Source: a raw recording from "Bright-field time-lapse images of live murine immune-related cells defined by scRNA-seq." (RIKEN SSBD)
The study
Single live mouse cells were filmed in bright field, then isolated with an automated cell picker and profiled by single-cell RNA sequencing, which gave each cell its type. One set covers three cell lines (T cell, leukemia, hematopoietic progenitor); the other covers primary blood CD4+ T, CD8+ T and B cells.

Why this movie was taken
It is one of many single-cell recordings, collected to pair each cell's label-free images with its sequencing-defined type. This cell was assigned to the T cell line; the three lines were imaged as a mixture (inferred from the file name). Greyscale transmitted light, Nikon Ti2-E inverted microscope, 20x objective, one focal plane. There is no reporter: brightness is optical contrast and depends on focus. 30 frames, 1 min apart, 0 to 29 min. The field is a 32 x 32 µm crop, enlarged 4x (bicubic) to 0.08 µm per pixel, so fine detail is limited; contrast is fixed and no frames were dropped or averaged. The crop appears re-centred on the cell in each frame (inferred), so travel across the dish cannot be read. No treatment or control is recorded; medium, temperature and substrate are unknown.

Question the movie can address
What do the outline, size and internal texture of this cell look like over 29 min, and do they change?

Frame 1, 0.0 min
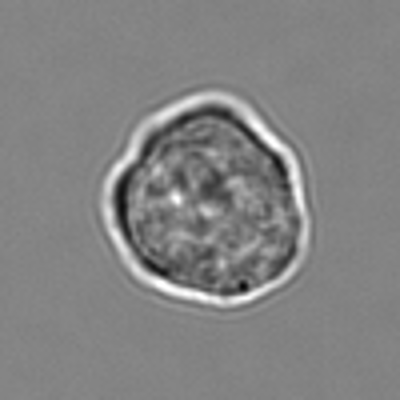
This is a single cell of a mouse T cell line, a proliferating lymphoid cell that normally grows in suspension or only loosely attached. In lymphocytes generally, a large nucleus fills much of the cell, and the thin cytoplasm around it holds mitochondria, vesicles and a cortex of actin and myosin beneath the membrane. Cortical tension pulls the cell toward a sphere, while local actin assembly, or pressure pushing weakened cortex outward, makes it bulge. The recording asks how much of this label-free architecture stays constant over 29 min, so that appearance can be paired with the cell's sequencing-defined identity.

The cell now looks intact: its edge is continuous and sharply refractile, and the interior is finely textured, with no shrinkage or detached blebs. At roughly 15 µm across, it is much larger than a resting blood lymphocyte (about 6–8 µm), as expected for a growing line. It is not fully round; broad, blunt corners and a shallow indentation on one shoulder suggest uneven cortical tension or gentle protrusion, though one frame cannot show movement. The central dark patch may be a nucleolus, and the compact dark granule at the periphery a vesicle or lipid droplet, but no nuclear boundary is clear, so cell-cycle stage remains open.

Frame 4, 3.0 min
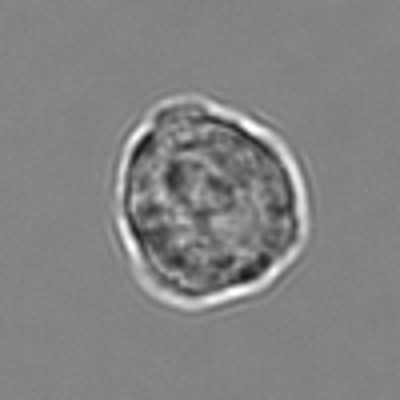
The T cell is actively remodelling its cortex: the edge bulges and pulls back at different sites within a minute or so. The shoulder indentation has smoothed out by 1 min, when a lobe swells near the peripheral granule with a shallow notch beside it. That lobe has largely drawn in by 3 min, while a small, pale dome appears at the opposite end. The dome interrupts the dark inner rim, which suggests a bleb, where pressure pushes out membrane from weakened or detached cortex before actin and myosin rebuild and retract it. An actin-driven ruffle remains possible, since one-minute sampling misses its expansion. Overall size changes little, so this looks like shape turnover in an intact cell.

Inside, the central dark patch now appears as two patches beneath a pale arc seen since 1 min. These may be nucleoli under a nuclear edge, which would favour interphase, but rotation or focus could rearrange them. The granule stays near the edge through 2 min, then becomes hard to separate from neighbouring dark patches.

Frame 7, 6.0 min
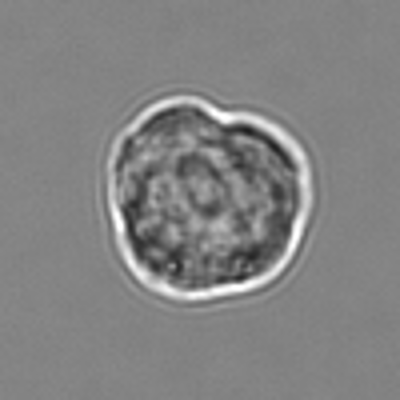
The T cell keeps redistributing its cytoplasm beneath a restless cortex, and the shoulder where the dome rose goes on bulging. The small pale dome merges into a broad, blunt contour by 4 min, while a shallow dent forms on the flank. By 5 min a wider lobe rises in the dome's region with a notch at its base; by 6 min the notch has sharpened and the flank dent has smoothed out. The lobe has a dark inner rim and textured contents, so cortex has probably reassembled beneath it, with local actomyosin contraction pinching the notch. Blebs in other cells retract over about 1–2 min (PMC4632591), so a lobe seen in two frames a minute apart could still be a bleb that is rebuilding its cortex, and its duration does not decide the matter. Overall size hardly changes.

The two central patches persist at 4 min, then give way to a dark-rimmed oval about 4–5 µm long, which weakens the simple two-nucleoli reading; a nuclear fold is also possible. Peripheral granules gain bright centres at 6 min, so focus or rotation may contribute.

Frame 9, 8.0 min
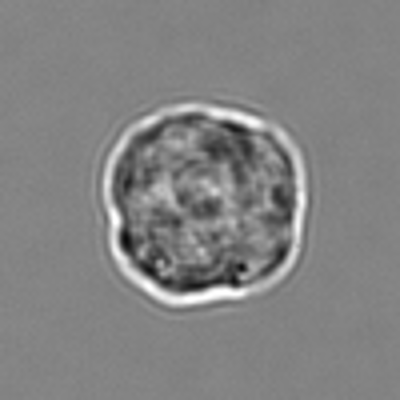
The T cell flattens its lobe within about a minute, but the weak region spreads along the margin before it firms up. By 7 min the top of the lobe has sunk while the shoulder beside it pushes outward, leaving a broad, low, granule-poor bulge with a faint, uneven rim. The shoulder across the notch also swells, so the cell becomes about 1 µm shorter and slightly wider. Cortex under this bulge is therefore probably still thin at 7 min, and bulging has now lasted on this side from 3 to 7 min. By 8 min both shoulders have evened out into a rounder outline about 16 µm across with a continuous edge, and the notch is almost gone. Actomyosin contraction under the lobe could have pushed cytoplasm toward more yielding cortex. A new indentation on the flank and a shallow one beside a dark granule suggest that tension is still uneven.

Internally, the dark-rimmed oval looks rounder at 7 min, then becomes a dark patch beneath a faint arc at 8 min. A nucleolus or nuclear fold seen at changing tilt or focus fits better than rapid remodelling. The peripheral granules stay near the same margin.

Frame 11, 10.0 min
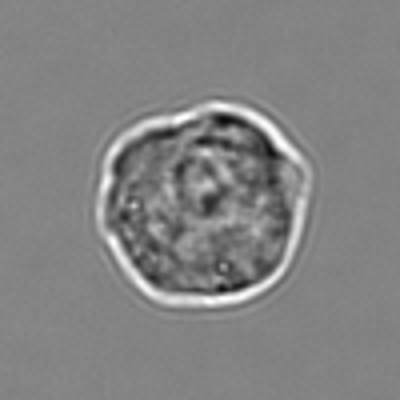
The T cell rounds up briefly, then pushes out its clearest bleb so far. By 9 min the dents have nearly smoothed out; by 10 min a pale, almost granule-free bulge about 2 µm deep projects from one shoulder, with a dark band across its base. That band fits old cortex left behind as pressure drives fluid cytoplasm beneath detached membrane; the thin, pale rim suggests little new cortex has assembled. This supports blebbing over an actin ruffle here, though actin is unlabelled. Beside it, a broader shoulder with a dark inner rim and a second dark arc beneath may be an older, cortex-backed bulge. A new notch closes off that shoulder on its far side, a likely site of contraction.

The dark-rimmed central oval returns at about its earlier size, now with a dark patch at one end, so it is probably a persistent nuclear feature, tilting or changing focus. Between 8 and 10 min one bright-centred granule seems to travel roughly 5 µm along the margin, while another shifts only 1–2 µm in the same sense around the cell. If their identities hold, a small turn of the cell may contribute, but rigid in-plane rotation cannot explain both; cytoplasmic flow or motor transport could add the rest.

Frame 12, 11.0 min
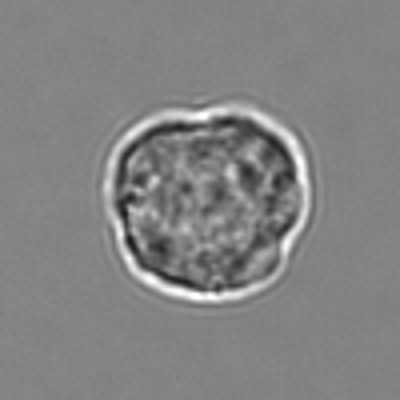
The T cell appears to shift its weak point around the margin: the previous bleb loses its pale, empty look, and a new one swells beside it. The former bleb site is now part of a broader shoulder with granular contents and a dark inner rim along much of its edge, which fits cytoplasm refilling and cortex rebuilding there. Next to it, past a sharp notch, a pale bulge about 6 µm wide and 2 µm deep carries a dark band at its base, the same arrangement that suggested detached membrane at 10 min. Blebs that arise one beside the next are known from other cells. Rotation could instead have carried the same bleb around, but dark granules on the opposite flank and the adjacent margin stay near their places, which argues against rigid in-plane turning.

The dark-rimmed central oval and the granules' bright centres are lost as the whole rim darkens, so focus or tilt probably changed; this is not evidence that the nucleus reorganised.

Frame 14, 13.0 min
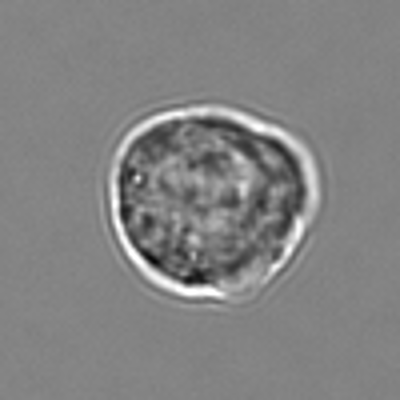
The T cell draws its outline smoother, but the bleb site stays unrepaired longer than the earlier ones. By 12 min the bleb's bright edge has broken down into a thin, uneven rim. By 13 min it no longer stands out as a separate bulge, yet its pale, granule-poor patch remains behind a barely visible edge. Cortex has probably not fully rebuilt there, though a thin or out-of-focus margin could look the same. The intact contour elsewhere and stable size argue against the cell bursting.

On the opposite shoulder, the notch moves about 5 µm along the margin in 2 min and becomes shallower. Granules on the far side and on the adjacent margin move about 2 µm around the cell in the same sense, if they are the same ones. A turn of roughly 15–20°, or cortical flow around the cell, could therefore carry part of the notch's travel, but the notch outruns the granules. The remainder is probably a contraction zone shifting through the cortex. A dark arc about 2 µm inside this shoulder may be old cortex beneath a bulge or the nuclear edge. The central patches change again, without revealing cell-cycle stage.

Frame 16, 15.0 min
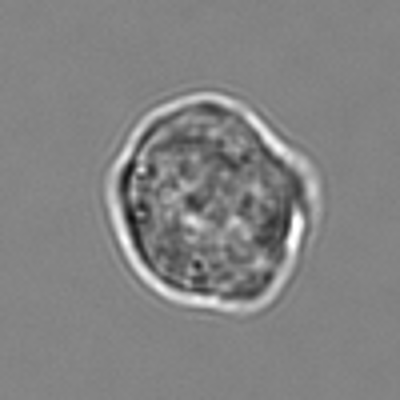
The T cell re-inflates its weak cortical patch, then resurfaces it within about a minute. By 14 min the pale site balloons into a rounded bleb about 5 µm wide, with a thin rim and a dark band across its base, supporting the idea that cortex there had stayed incomplete. Its smooth dome argues further against rupture. By 15 min the bleb has merged into a broad, granular corner with a continuous edge and a dark inner rim, so cytoplasm has probably filled it and new cortex assembled.

Meanwhile the opposite pole bulges, lengthening the cell from about 15 to 17 µm along that axis while one flank flattens. Contraction there could drive cytoplasm into this lobe; the dark arc 3–4 µm beneath its edge may be old cortex or the nuclear boundary. A faint rim overlapping a brighter edge on the adjacent shoulder may be a small bleb or fold at another height.

Two bright-centred granules line the far margin near earlier positions, arguing against large in-plane rotation.

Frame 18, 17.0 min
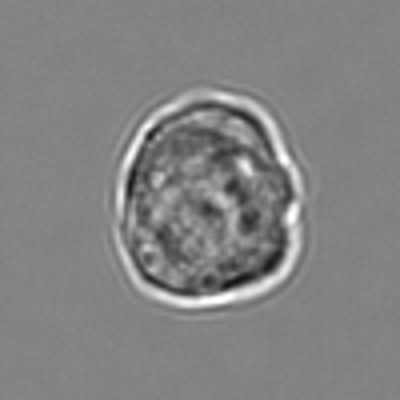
The T cell draws in its side lobe and shifts its bulging toward the neighbouring flank. The faint, overlapping rim at 15 min becomes one rounded, continuous shoulder by 16 min, supporting a small bleb or lobe at another height rather than a fold. By 17 min this shoulder has shrunk, leaving a sharp notch beside it, while the once-flat flank and the adjoining pole swell into a broad cap. The cap's pale, granule-poor interior and dark outer rim suggest fluid cytoplasm beneath membrane already backed by some cortex; contraction near the notch probably helped push it there.

The cell is about 16 µm in both directions at 16 min, then lengthens to about 17 µm as it narrows to about 15 µm. Its footprint is only about 4% smaller than at 15 min, so cytoplasm is mainly being redistributed, and volume loss is not established.

Two dark arcs now lie beneath the cap. One may be old cortex and the other the nuclear boundary, but neither is confirmed. The granule at the opposite pole stays near the margin, which argues against large in-plane rotation.

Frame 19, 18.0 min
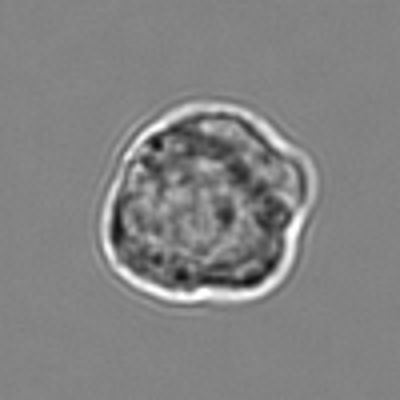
The T cell pulls in its polar cap and bulges sideways again, going from about 17 µm long and 15 µm wide to roughly 15–16 by 17 µm within a minute. Beside the persistent notch, the low shoulder swells into a lobe about 4–5 µm wide, while the opposite flank fills out. Contraction around the cap could push cytoplasm into both. The lobe is pale beneath its edge but already has a dark inner rim, so it may be a bleb rebuilding cortex. Dark granules cluster at its base by the notch, perhaps held back there by old cortex.

The long axis has swung round while the footprint stays the same to within about 1%, which is what redistribution of a fixed volume would give, although height is unseen. A shallow new notch on the far margin suggests another local contraction.

Under the cap, a smaller pale pocket remains, but the two arcs have become a broken, granular band. That fits old cortex breaking down as cytoplasm refills the cap, although focus or tilt could also blur a nuclear edge.

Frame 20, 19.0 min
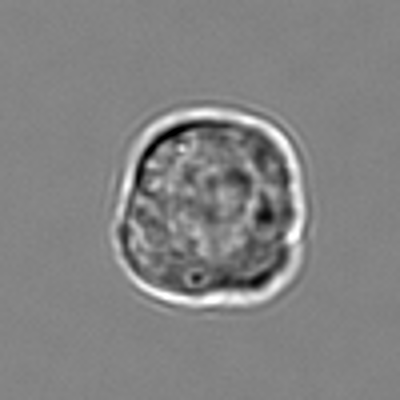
The T cell retracts the side lobe within a minute, narrowing from about 17 to 15 µm while its length stays near 15–16 µm. A nearly straight flank with a continuous edge replaces the lobe, which fits rebuilt cortex contracting and returning cytoplasm to the body. The notch persists just beyond it, so contraction there seems to outlast the lobe. No comparable bulge appears elsewhere and the footprint drops by about 5%, so the displaced volume may have gone into cell height.

The polar cap becomes smoothly rounded and fills with granular cytoplasm. Its pale pocket and underlying band are nearly gone, favouring old cortex breaking down over a displaced nuclear edge. On the far flank, a small dark step in the rim may mark a new bleb or contraction.

Bright spots now lie near where dark granules sat under the cap's shoulder, probably the same organelles at another height. The dark-rimmed central oval returns too, with a dark patch at one end, again suggesting a persistent nuclear feature. Near the notch, the granule cluster now appears as one compact dark body, but fusion cannot be inferred.

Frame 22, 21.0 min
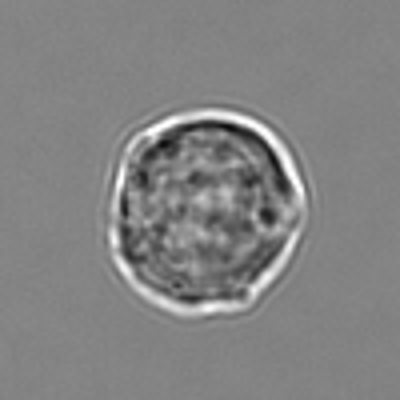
The T cell spreads its bulging and contraction around the margin. By 20 min it rounds out to about 16 µm across; the old notch opens into a blunt corner, while a dent on the far flank smooths away by 21 min. The footprint regains about 5% within a minute, which argues that the narrow outline at 19 min was not volume loss. By 21 min the flank below the corner has straightened and a new sharp step appears about 5–6 µm along the margin from the old notch. Because the edge between was smooth at 20 min, this is probably a fresh contraction or fold.

At the corner, the dark inner rim is replaced by a pale patch, suggesting locally thin cortex. The opposite shoulder carries a thin, pale rim over dark granules, perhaps a small bleb.

The compact body stays within about 1 µm and gains a bright halo at 20 min that fades by 21 min. That favours one rounded vacuole or lipid droplet over a granule cluster. Changing focus probably explains the halo, the shoulder granules turning dark and the loss of the central oval.

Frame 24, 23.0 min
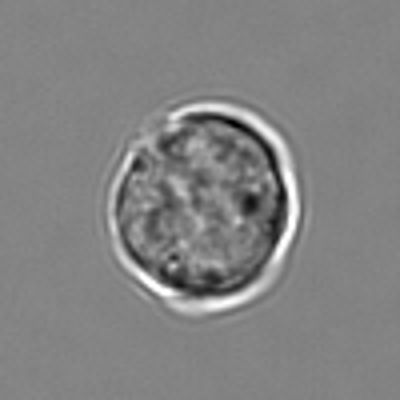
The T cell relaxes its corner and fold, then shifts the weakness to two other parts of the margin. By 22 min the corner's pale patch is replaced by a dark inner rim and the sharp step has smoothed out, consistent with cortex rebuilding and local tension easing. By 23 min the opposite shoulder, which seemed to carry a small bleb at 21 min, loses its refractile edge over about 4 µm. A faint boundary remains over dark granules, so locally thin cortex or tilted membrane fits better than rupture. The footprint is only about 3–5% smaller than at 21 min, and a similar patch at 13 min recovered.

At the lower-curving margin near the former step, a faint bulge at 22 min becomes a shallow crescent by 23 min, probably a low bleb or fold at another height.

The compact body nears the edge, then sits about 2 µm farther inward, while a small granule pair stays put between 22 and 23 min. Cytoplasmic flow or transport therefore explains the shift better than rigid in-plane rotation.

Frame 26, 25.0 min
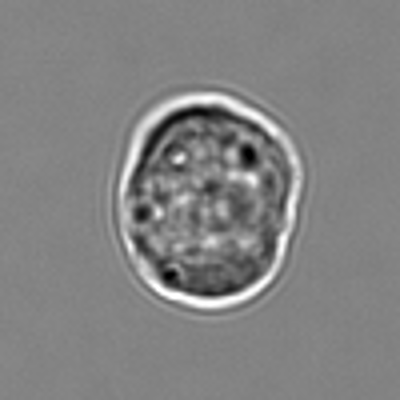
The T cell restores its weakened shoulder and then bulges there. By 24 min a thin, continuous edge spans the 4 µm gap above the dark granules, and by 25 min that site is a broad cap with a bright edge and thick, dark inner rim. This recovery argues against rupture and fits cortex rebuilding, although membrane tilting back into view could look similar. Meanwhile the adjoining flank thins in turn: at 24 min its rim fades over several micrometres beside a pale, granule-poor strip, and by 25 min it is bright again.

The low crescent merges into a smooth margin. As the cap swells, the opposite flank gains a shallow indentation and the cell lengthens from about 16 to 17 µm, with its width near 14–15 µm. Contraction at that flank could drive cytoplasm lengthwise.

The compact body shifts about 3.5 µm toward the cap between 24 and 25 min, while a granule on the opposite margin hardly moves, favouring cytoplasmic flow or transport over rigid in-plane rotation. A granule-poor zone at the far pole may be recently redistributed cytoplasm, but no clear nuclear edge identifies it.

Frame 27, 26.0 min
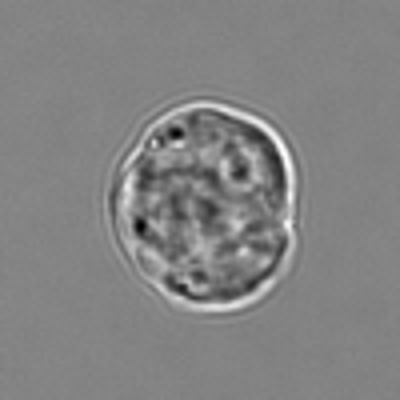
The T cell loosens the cap it had just rebuilt and lets a low bleb rise along the adjoining flank. The cap loses its thick, dark inner rim and flattens slightly. On the flank, a pale, nearly granule-free crescent 1–2 µm deep opens beneath a faint outer boundary. A dark granule stays near its place as this boundary moves outward, which favours membrane lifting from old cortex over the whole margin shifting, though a tilted edge remains possible.

The opposite indentation sharpens into a narrow notch, below a shoulder that has gained a dark inner rim. Contraction there may have helped drive fluid toward the crescent. Length stays near 17 µm and width near 15 µm, so this is redistribution without clear volume change.

The compact body probably shifts only about 1 µm and gains a pale halo, likely a focus effect. A dark band now lies 4–5 µm beneath the cap; it could be a nuclear edge or old cortex. Granules reappear at the far pole, so its granule-poor zone was transient or focus-dependent.

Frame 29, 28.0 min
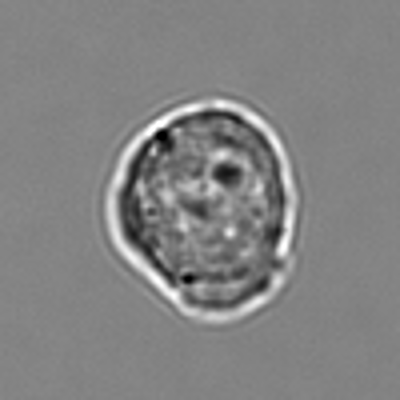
The T cell refills its flank bleb within a minute and then opens a new cap at the far pole. By 27 min the pale crescent has become a continuous, dark-rimmed flank, consistent with cortex rebuilding. However, the edge thickens around nearly the whole cell, so focus contributes and rim darkness alone cannot prove repair.

The notch on the opposite flank relaxes to a shallow dent by 27 min. By 28 min a sharp step lies about 3 µm closer to the far pole, probably a new or shifted contraction. The far pole already pushes out about 0.6 µm by 27 min; by 28 min it is a distinct cap about 8 µm wide, with a pale zone opening above a dark band 2–3 µm beneath its edge. A granule at the end of that band stays within 1 µm while its gap to the edge grows, favouring old cortex over a displaced nucleus, although the edge itself moves little in that last minute. The cap already has a dark inner rim, so new cortex may be forming.

The cell lengthens slightly to about 17 µm, its width near 14–15 µm. The compact body shifts about 1 µm and looks larger, but defocus could explain this apparent growth. The band beneath the earlier cap is gone by 27 min, weakening a stable nuclear edge there.

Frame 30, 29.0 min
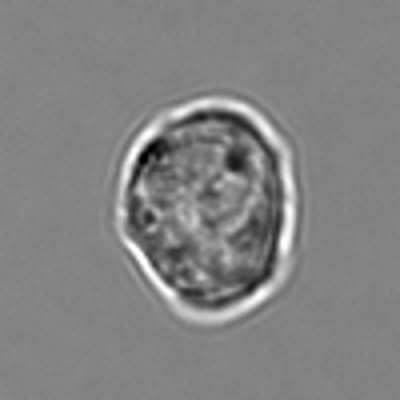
The T cell refills its far-pole cap within a minute and contracts the adjoining flank. Granular cytoplasm replaces most of the pale zone, and the dark basal band is largely gone, favouring old cortex breaking down over a nuclear edge. The nearby step has smoothed into a continuous edge, while the flank across from it flattens below a blunt corner. Contraction there could squeeze cytoplasm lengthwise: the cell narrows from about 15 to 14 µm and remains about 17 µm long, with its height unseen.

The compact body moves about 1 µm and looks smaller, supporting defocus rather than growth at 28 min. Beside it, a pale arc now curves around a finely textured area, possibly a nuclear contour, but still not clear enough to stage the cell cycle.

Over 29 min, this cell keeps an intact body and a granular interior, while its outline turns over within minutes, probably through repeated blebbing and cortical repair. Beneath that turnover lies a slower change: the footprint over the last ten minutes averages about 7% less than over the first ten, and since about 23 min the cell has stayed drawn out along one axis. One image would therefore be a poor guide to its shape.

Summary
This T-line cell behaves as a pressurised body inside an uneven contractile cortex. Probably, actomyosin contraction raises pressure, weak sites bulge, and cortex rebuilds beneath the membrane and draws it back, though neither actin nor myosin is labelled. The cell starts at about 15 µm, blunt-cornered and intact. Lobes and dents come and go from 1 to 8 min, with one shoulder bulging from 3 to 7 min. A clear bleb, pale and nearly granule-free above a dark basal band, appears at 10 min; a second opens beside it at 11 min, leaves a weak-edged patch at 13 min, and re-inflates at 14 min before filling with granules by 15 min. Meanwhile a notch travels about 10 µm around the margin from 10 to 17 min. Caps and lobes then alternate, and the cell widens and narrows by 1–2 µm within minutes (17–20 min). A faint gap in the edge at 23 min is continuous again by 24 min, arguing against rupture. From about 23 min the cell stays elongated along one axis, reaching about 17 by 14 µm at 29 min, still intact and granular. Caps form at both ends, so no front or rear is evident, and no division occurs.

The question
The movie answers it partly. The outline clearly changes: blunt-cornered at 0 min, blebbed at 10 min, capped at 17 min, nearly round at 20 min, slightly oval with a faint edge gap at 23 min, and elongated at 29 min. The cell's diameters stay within about 14–17 µm, but its footprint averages about 7% less in the last ten minutes than in the first ten. Height is unseen, so this could be a taller cell or lost volume. The interior stays granular, and some granules relocate. Its finer pattern changes too, but focus and tilt do as well, so nuclear organisation and cell-cycle stage remain unresolved. Two other recordings of the T line also show restless, bulging outlines, but neither shows the footprint decline: one grows by about 6% and the other holds steady. Shape turnover may therefore be common in this line and the shrinkage particular to this cell, though three cells are too few to say.

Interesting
1. Weakness persists at one region of cortex (11–14 min), beside the site that blebbed at 10 min, which could mean incomplete repair leaves a site prone to blebbing again. Confidence is moderate for the recurrence and low for the cause. The travelling notch outruns nearby granules, so it may be a moving contraction, as in the cortical waves of mouse blastomeres (PMC8982894); partial turning of the cell probably contributes up to 13 min. Faster imaging with membrane and F-actin reporters, with and without myosin II inhibition, would test both and separate blebs from ruffles.

2. A compact dark body, followed from about 19 min, moves mostly between 22 and 25 min and ends roughly 4–5 µm nearer one pole. It may be a lipid droplet or vacuole carried by flow or motors. The displacement is fairly secure if its identity holds; the mechanism is not, since out-of-plane rotation could contribute. Lipid and lysosome dyes, z-stacks and microtubule disruption would help.

3. Blebbing continues throughout without visible collapse. It could reflect the line, loose adhesion, a weak cortex, or a response to handling or light. Bulges also appear in a leukemia-line recording and, lower and smoother, in a progenitor-line one, so they do not look unique to T cells. In primary T cells, partial loss of Arp2/3 activity is enough to trigger blebbing (PMC7028084). I cannot choose between these. Tests could vary adhesion and light dose, add viability and annexin V markers, and compare bleb rates and actin-regulator expression across the sequenced cells.

